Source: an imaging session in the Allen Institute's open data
# A motor cortex neuron that works hardest when the reward is almost there

For fourteen minutes, one neuron in a mouse's motor cortex pulled a water spout toward the animal's mouth. The more active the cell, the faster the spout came. Four times the link between them was weakened, until the same activity moved the spout less than a quarter as far as at the start.

The neuron's activity grew. It roughly doubled over the last five millimetres of the seven-millimetre journey, though the cell still often idled at the outset. Its final burst began as the tongue first touched the approaching spout. The cell moved the spout, and reaching the spout seemed in turn to excite the cell. This arrangement earned 55 rewards in a row. After the last weakening it failed on 13 of 21 trials, nearly always with the spout stranded short of the tongue. The burst was as large as ever when it came, but a slow start now cost too much time.

## The circuit and the task

The cells lie 150 µm below the surface of primary motor cortex, in layer 2/3, of a five-month-old female mouse. Neurons in this layer combine sensory and other long-range input, excite and indirectly inhibit one another, and feed the deeper cells that carry commands out of the cortex. Two-photon calcium imaging followed 28 hand-picked cells through 104 seconds of rest and then 76 trials. They are presumably excitatory, given the mouse's genetic driver, but their type was not confirmed. Activity is given here as fluorescence in percent above each cell's own baseline, and changes in it as percentage points. Fluorescence also includes light from surrounding tissue, and changes when the brain moves in the focus.

One cell, the conditioned neuron, controlled the spout. After a tone it had ten seconds to bring the spout in, and a lick then released water. The spout stayed for at least three seconds and, after a reward, until the neuron had gone quiet. It then withdrew, and the next tone followed about 0.7 seconds later. The gain, meaning spout speed per unit of activity, was cut to 78, 48, 30 and 23% of its starting value at trials 6, 13, 24 and 56. The spout responded to raw brightness, so a fading of about 12% over the session made the task harder still.

Other work has established the basic result. In a closely related task, mice raised a conditioned neuron's activity about twofold within 40 trials, mainly in the last second before reward, while most surrounding cells changed little. Connections within layer 2/3 changed as well (Daie and colleagues, bioRxiv, 2026). The measurements below come from this one session. The mouse's earlier training is not recorded, though it licked ahead of the water from the first trials and so probably knew the apparatus.

## The conditioned neuron doubled its activity before reward

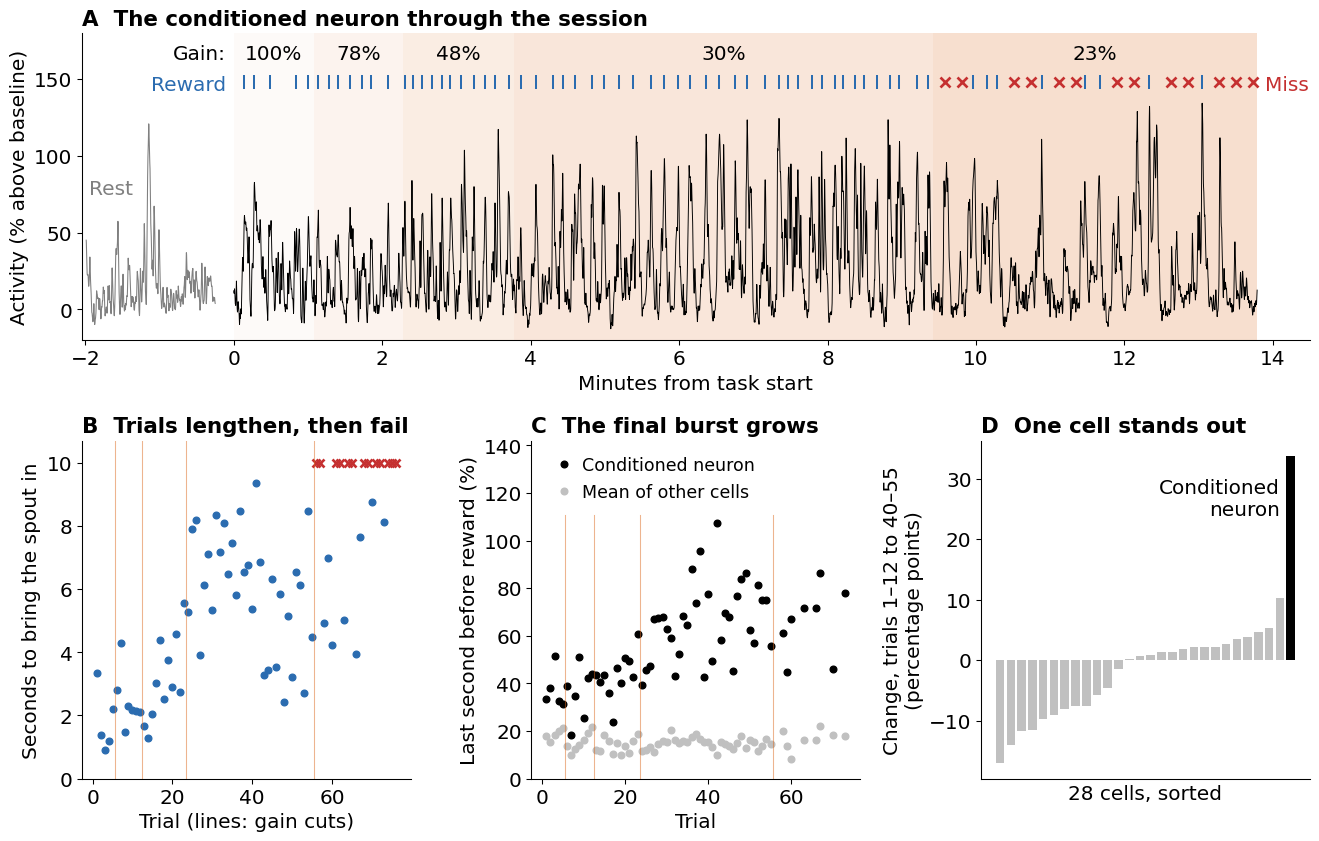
The early trials asked almost nothing of the cell. Its resting signal, noise included, would have brought the spout home in 99% of ten-second stretches at the starting gain. That share falls to 58% at the third gain, 16% at the fourth and 12% at the last. Only from trial 24 did reliable success demand much more than rest.

In the second before reward, the neuron averaged 37% above baseline on trials 1–12 and 71% on trials 40–55, some seven minutes later (panel C). The rise was steady, with a rank correlation of 0.76 against trial number. It was not simply that a lower gain takes more activity to finish a trial, because activity just after reward, which moved nothing, also rose from 54% to 99%. Nor was it due to earlier licking, because activity in the second before the first lick rose from 31% to 61%. The other 27 cells went from 17% to 14% on average, so the field as a whole had not become more active.

The growth was selective. Against the conditioned neuron's 34 points, the next cell added 10 and the median cell less than one, while ten cells lost more than five (panel D). The runner-up was a close partner of the conditioned neuron, but brain movement may account for half of its gain. The likeliest mechanism is stronger drive to the conditioned neuron and perhaps a few partners, whether from changed synapses or from greater effort.

The growth spared the start of the journey. Over the first two millimetres, where the spout lingers whenever the cell is quiet, activity stayed at about 11%. Between two and five millimetres it rose from 22% to 44%, and beyond five from 35% to 67%. That did not make up for the lost gain, and the median trial lengthened from 2.2 seconds at the start to 6.9 seconds on trials 24–39. It recovered to 5.3 seconds on trials 40–55, at unchanged gain. This recovery is the best behavioural sign of learning here, and it is a modest one (p = 0.02). Larger bursts were not the only way to succeed: the unfaded signal of the first 12 trials, drinking periods included, would have met even the lowest gain in 95% of ten-second stretches.

## The final burst began with the first lick

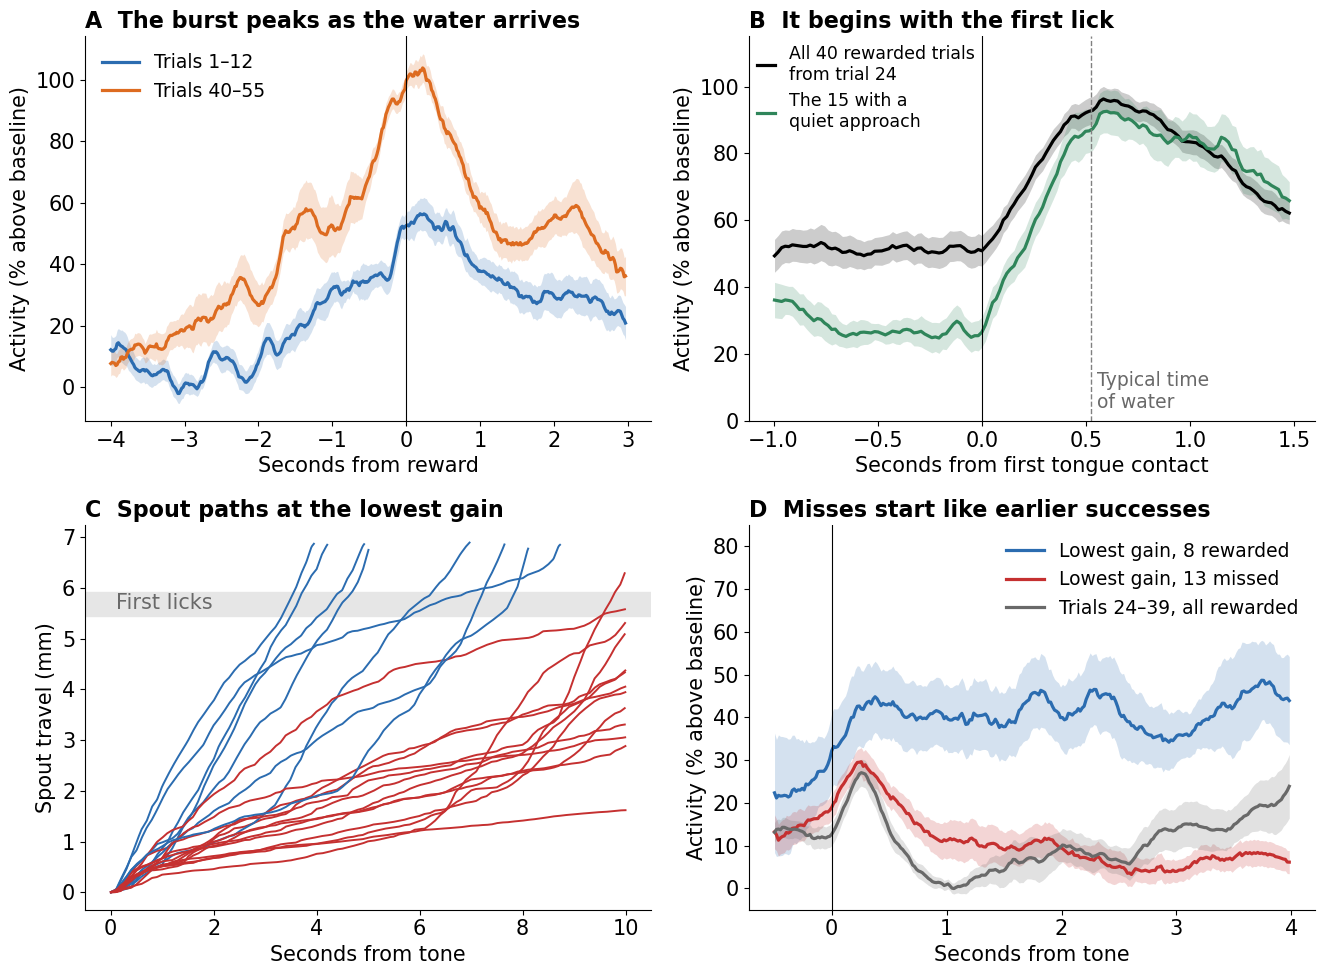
The neuron's signal peaked about 0.15 seconds after the water was released, when the spout had nowhere left to go (panel A; shading shows standard errors). The mouse's first lick typically came half a second before the water, with the spout 5.7 mm along. On 62 of 63 rewarded trials the tongue touched the spout before it had finished moving.

Some activity before reward is guaranteed, since activity is what brings the spout. More telling are the trials on which the spout crept forward while the neuron was fairly quiet. When it crept past 3 mm, a burst followed within about a second on 6 of 26 trials. When it crept past 5.25 mm, close to licking range, a burst followed on 12 of 18.

The burst was timed to the lick, however, and not to the nearness of the spout. From trial 24 onward, average activity held level at 51% until the tongue made contact, and then climbed to 92% in about half a second (panel B). It rose on 38 of 40 rewarded trials. On the 15 with a quiet approach, it went from 26% to 85%. Water was not needed to start the climb, which was well under way before any arrived. Nor was licking enough in itself, for when the mouse resumed licking after its drink, the neuron rose by only about 6 points.

The probable explanation is a positive feedback loop that runs through the outside world. The neuron brings the spout within reach, the mouse licks, and input related to that contact or movement drives the neuron harder, which carries the spout over its last millimetre or so. Touch, mouth movement and expectation of water cannot be separated here. As a guess, activity late in the journey grew because it was the activity most closely followed by reward, and so the most strongly reinforced.

## At the lowest gain, a slow start became too costly

The final cut slowed the spout by only a quarter. Had the 32 preceding trials simply been stretched in proportion, 22% would have run out of time. In fact 62% of the remaining trials did. But the field was also about 4% dimmer than in the preceding block, and allowing for this raises the expected share to 41%. The remaining excess could be chance (p = 0.17). Twelve of the 13 misses ended short of the usual first-lick position, typically about 4 mm along (panel C above).

On misses the neuron still answered the tone with a brief rise, but then fell almost to baseline (panel D above). Between 1 and 3.5 seconds after the tone it averaged 7%, against 40% on successful trials. Some such gap must exist, since the neuron decides the outcome, and the lull was nothing new. Trials 24–39, all rewarded, averaged 8% over the same period. At the 30% gain the neuron averaged under 15% on 19 of 32 trials and made up the distance every time. At the lowest gain it did so on 11 of 21 trials, and ten of those were missed.

Much else stayed intact. The other cells responded to the tone about equally on misses and successes, by 6 and 5 points. When the spout did arrive, the final burst was still 66%, and the mouse licked about 19 times per reward, against 18 before.

The simplest reading is that a habit of starting slowly, affordable at one gain, left too little time at the next. The mouse may also have tried less. Undoing both the cut and the fading would have rescued only four of the misses outright, and the other cells were slightly quieter on misses (9% against 13%, a borderline difference). Mice are known to reach a breaking point when ever more motor cortex activity is demanded for a reward (Journal of Physiology, 2023, 601:631). Because the lowest gain came last, difficulty and fatigue cannot be told apart.

## Much of the surrounding pattern followed brain movement

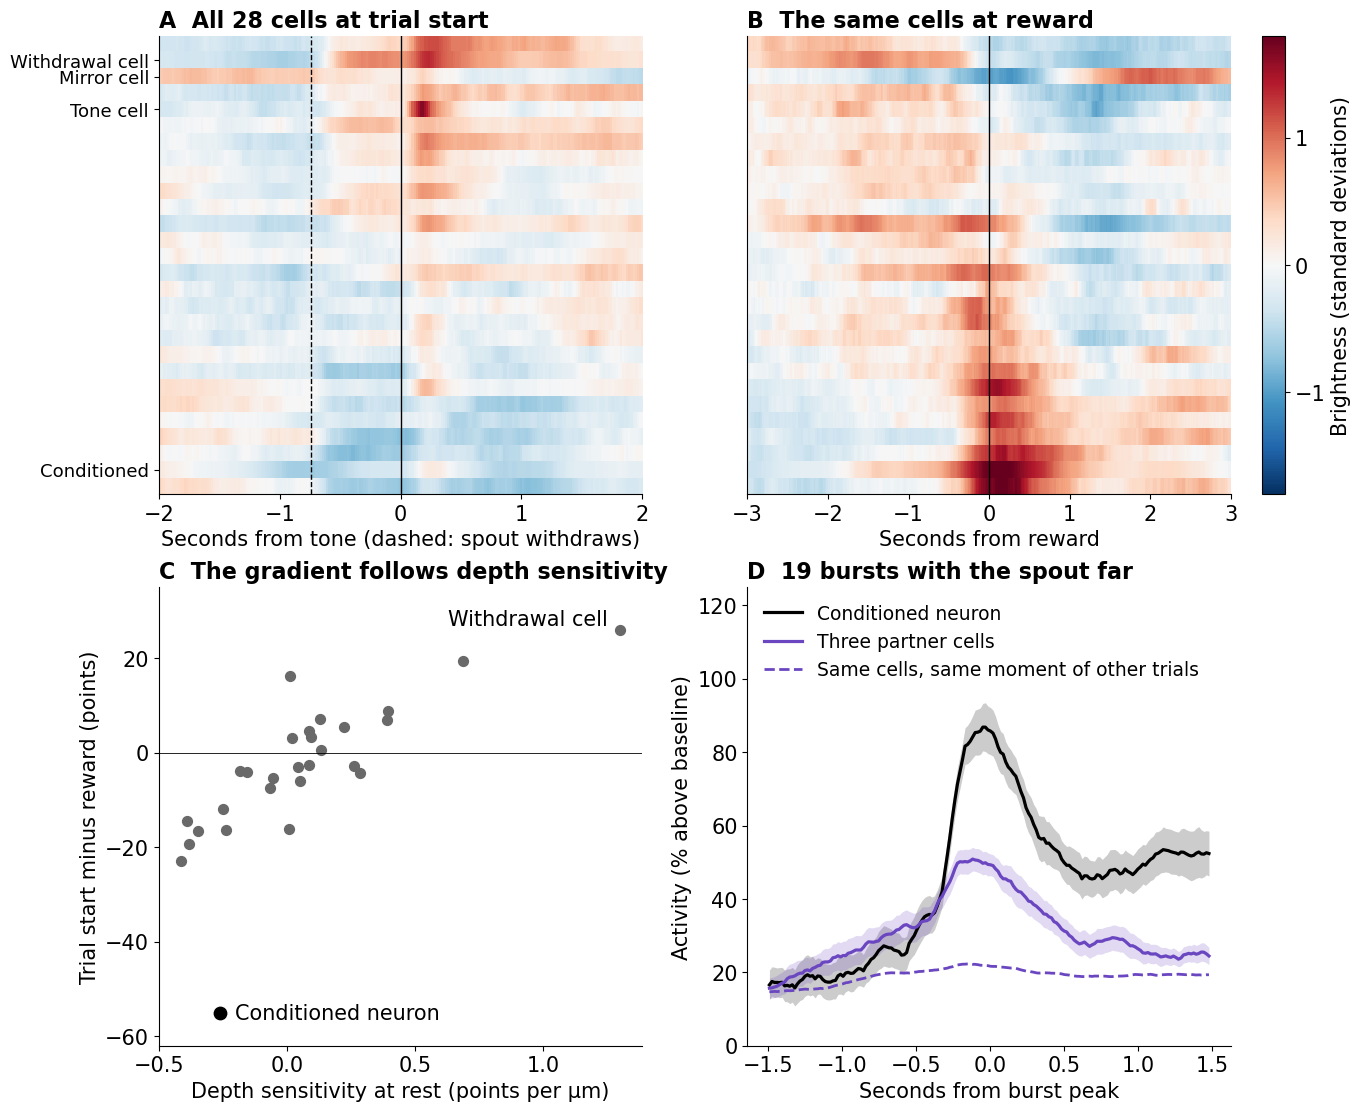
The surrounding cells appeared to divide the trial between them. Eleven of the 28 brightened when the spout withdrew, 16 at the tone and 15 around reward, each beyond what randomly shifted event times produce. The cells run along a gradient, from those brightest at the start of the trial to those brightest at its end (panels A and B).

Much of this gradient is probably not firing. The brain shifted by an estimated 10 µm in depth, starting at about the first lick, and moved back when the spout withdrew. Such a shift carries some cells into focus and others out of it. Each cell's depth sensitivity, meaning how its brightness varied with depth at rest, predicted its place on the gradient (a correlation of 0.84 across the 27 surrounding cells; panel C). Half the cells, 14 of 28, also dimmed one to two seconds after reward. This too followed depth sensitivity (0.71), and should not be taken as inhibition.

The conditioned neuron stood well apart from this trend. Movement accounts for only a few points of its burst or its growth, and the growth was already present before the first lick.

## The neuron also burst with the spout far away

The conditioned neuron did not need a lick in order to burst. Of its 95 large bursts, 54 peaked within a second of reward, but 19 came during trials with the spout still far away and no lick touching it. These far bursts were nearly as large, and seven of them directly followed the tone. Each necessarily shortened its trial. Three occurred on trials 24–39 and eight on trials 40–55, which hints that the mouse was learning to produce them, though the counts are small.

Far bursts were shared events. Most cells rose a little, and three ran about 20 to 25 points above their level at the same moment of other trials, which the shift in depth does not explain (panel D above). One of the three, whose brightness barely depended on depth, averaged about 40% during far bursts and only 20% during reward bursts.

The conditioned neuron may therefore receive two streams of drive, one engaged while the mouse waits for a distant spout and one engaged as it licks for water. Each may correspond to a different movement of the body. Pairs of cells that fluctuated together at rest also did so during trials (a correlation of 0.75 across pairs). The mouse may have worked with patterns its cortex already produced, although shared background light would also keep such pairings stable.

## One cell dipped when the others fired

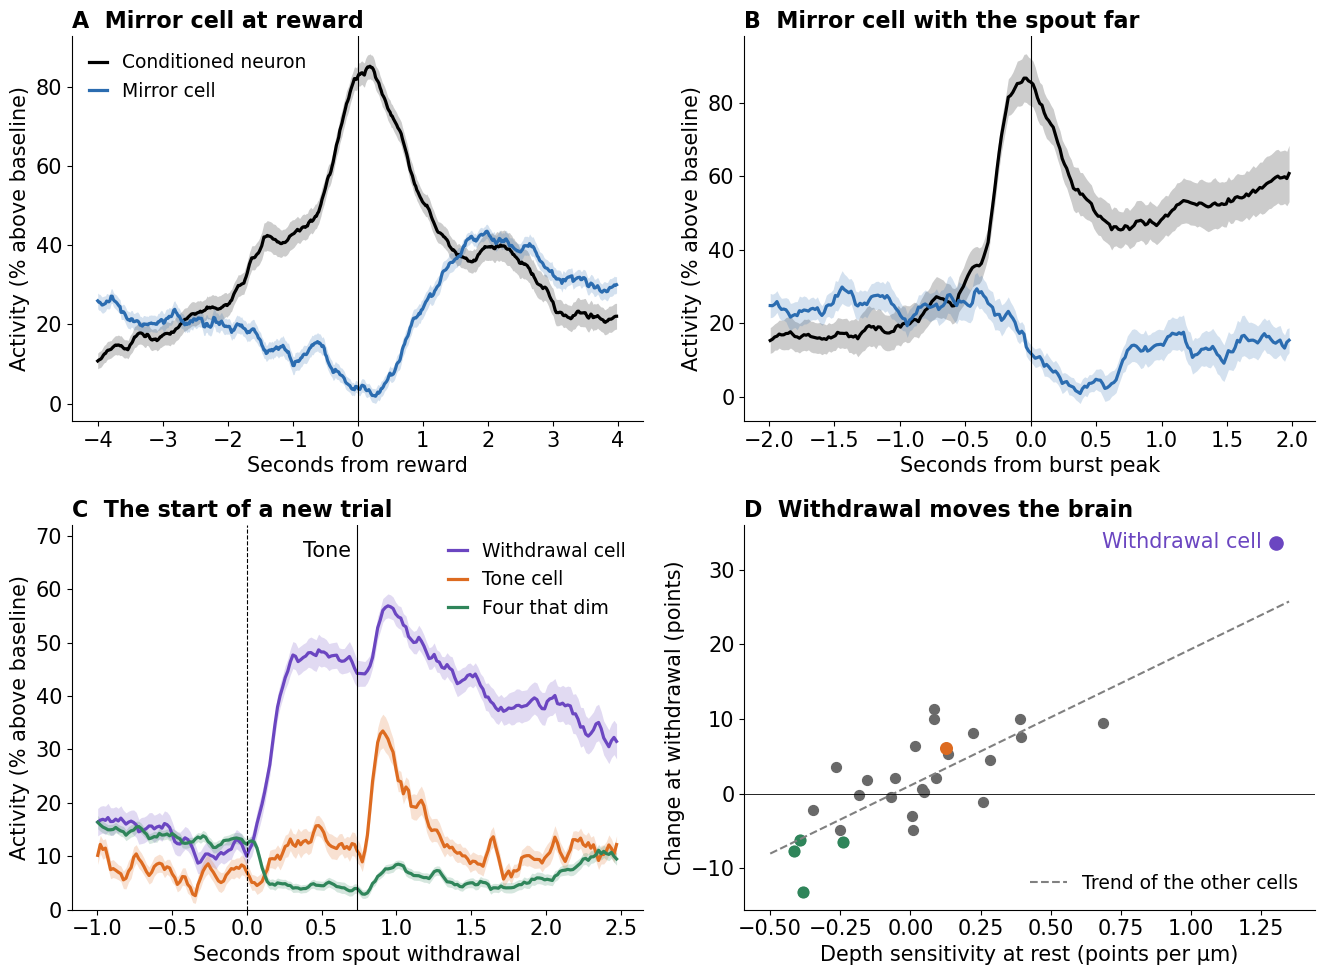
Most pairs of cells rose and fell weakly together, with a median correlation of 0.21. One cell, called here the mirror cell, ran against 23 of its 27 neighbours. It hovered about 21% above its floor, sank to 2% at reward, and rebounded to 40% two seconds later (panel A). That swing from low to high appeared on virtually every rewarded trial.

The suppression did not need reward or contact with the spout. The mirror cell dropped by about 20 points during the conditioned neuron's far bursts, falling on 17 of the 19 (panel B). Its correlation with that neuron was −0.25 during the task and −0.15 at rest, though the rest was too brief to be sure of the latter. Its dips trailed the conditioned neuron's activity by 0.1 to 0.3 seconds. Its brightness hardly depended on the depth of focus, and stray light from active neighbours would have pushed it up, so neither readily explains the dip.

This looks like a steadily firing cell that is inhibited whenever the local network surges. In the study by Daie and colleagues, stimulating small groups of layer 2/3 cells often suppressed neurons more than about 60 µm away. Local inhibitory cells could do the same here, with the rebound reflecting release from inhibition. That is a guess, and a shared input with opposite effects on the two cells would look the same.

## The withdrawal moved the brain, and the tone excited cells

The spout's withdrawal was the first sign that a new trial was coming. One cell, the withdrawal cell, brightened by 35 points, reaching half its response in 0.15 seconds, and did so on 59 of 63 withdrawals after a reward (panel C above). After misses, when the spout was usually already out of reach, it rose by only 10 points.

This was also the most depth-sensitive cell in the field, and four cells with the opposite sensitivity dimmed at the same moment, within little more than a tenth of a second. Across all cells, depth sensitivity predicted the change at withdrawal with a correlation of 0.87 (panel D above). The coarsely measured shift in depth would give the withdrawal cell about 9 of its 35 points, and the trend among the other cells suggests 20 to 25. The mouse probably changed posture as the spout left, and how much firing accompanied that is uncertain.

The response to the tone is more clearly neural, since it bore little relation to depth sensitivity. One cell changed only weakly at withdrawal but gave a sharp pulse at the tone, peaking after 0.14 seconds and falling to half a tenth of a second later. The conditioned neuron rose too, by about 13 points. The circuit thus carried a brief signal of trial onset, probably inherited from sensory or arousal pathways.

## Some active cells had little to do with the trial

The timing of withdrawal, tone and reward predicted 40% of the conditioned neuron's variance in held-out stretches of the session, and 14% for the median cell, movement effects included. For about a quarter of the cells it predicted under 5%. Some of these were simply faint, but three stood out.

One followed no trial event, yet became active when the task began. It was almost never strongly active at rest, was so for 26% of the first 100 seconds of the task, and fell back to 4% of the time after the third minute. It may follow an arousal or novelty signal that wears off. A second was nearly independent of the entire field, with a mean correlation of 0.01 with the other cells, and it too went largely quiet after three minutes.

The third was the conditioned neuron's closest partner at rest, with a correlation of 0.71, helped by one large shared burst. This was the cell that joined the far bursts but largely sat out those at reward. It was only loosely tied to the trial because far bursts came at irregular times. A cell that looks uninvolved in a trial average can thus belong to the very events that make a trial fast.

## What the session suggests

A neuron wired to a machine keeps its ordinary inputs, and what the machine makes the animal do can become one of them. Here one cell doubled its activity within minutes while its neighbours, on average, did not. Once it had brought the spout within reach, the first lick appears to have fed back onto it and finished the job. The activity needed to get the spout moving from far away remained sporadic, and that is where the lowest gain defeated it.

This is one conditioned neuron in one mouse, with no measure of limb or whisker movement and no control in which the spout moved by itself. The account does make a prediction. A spout driven into licking range by the experimenter should evoke the burst at the first lick, without any earlier work by the neuron, and one stopped just out of reach should not.

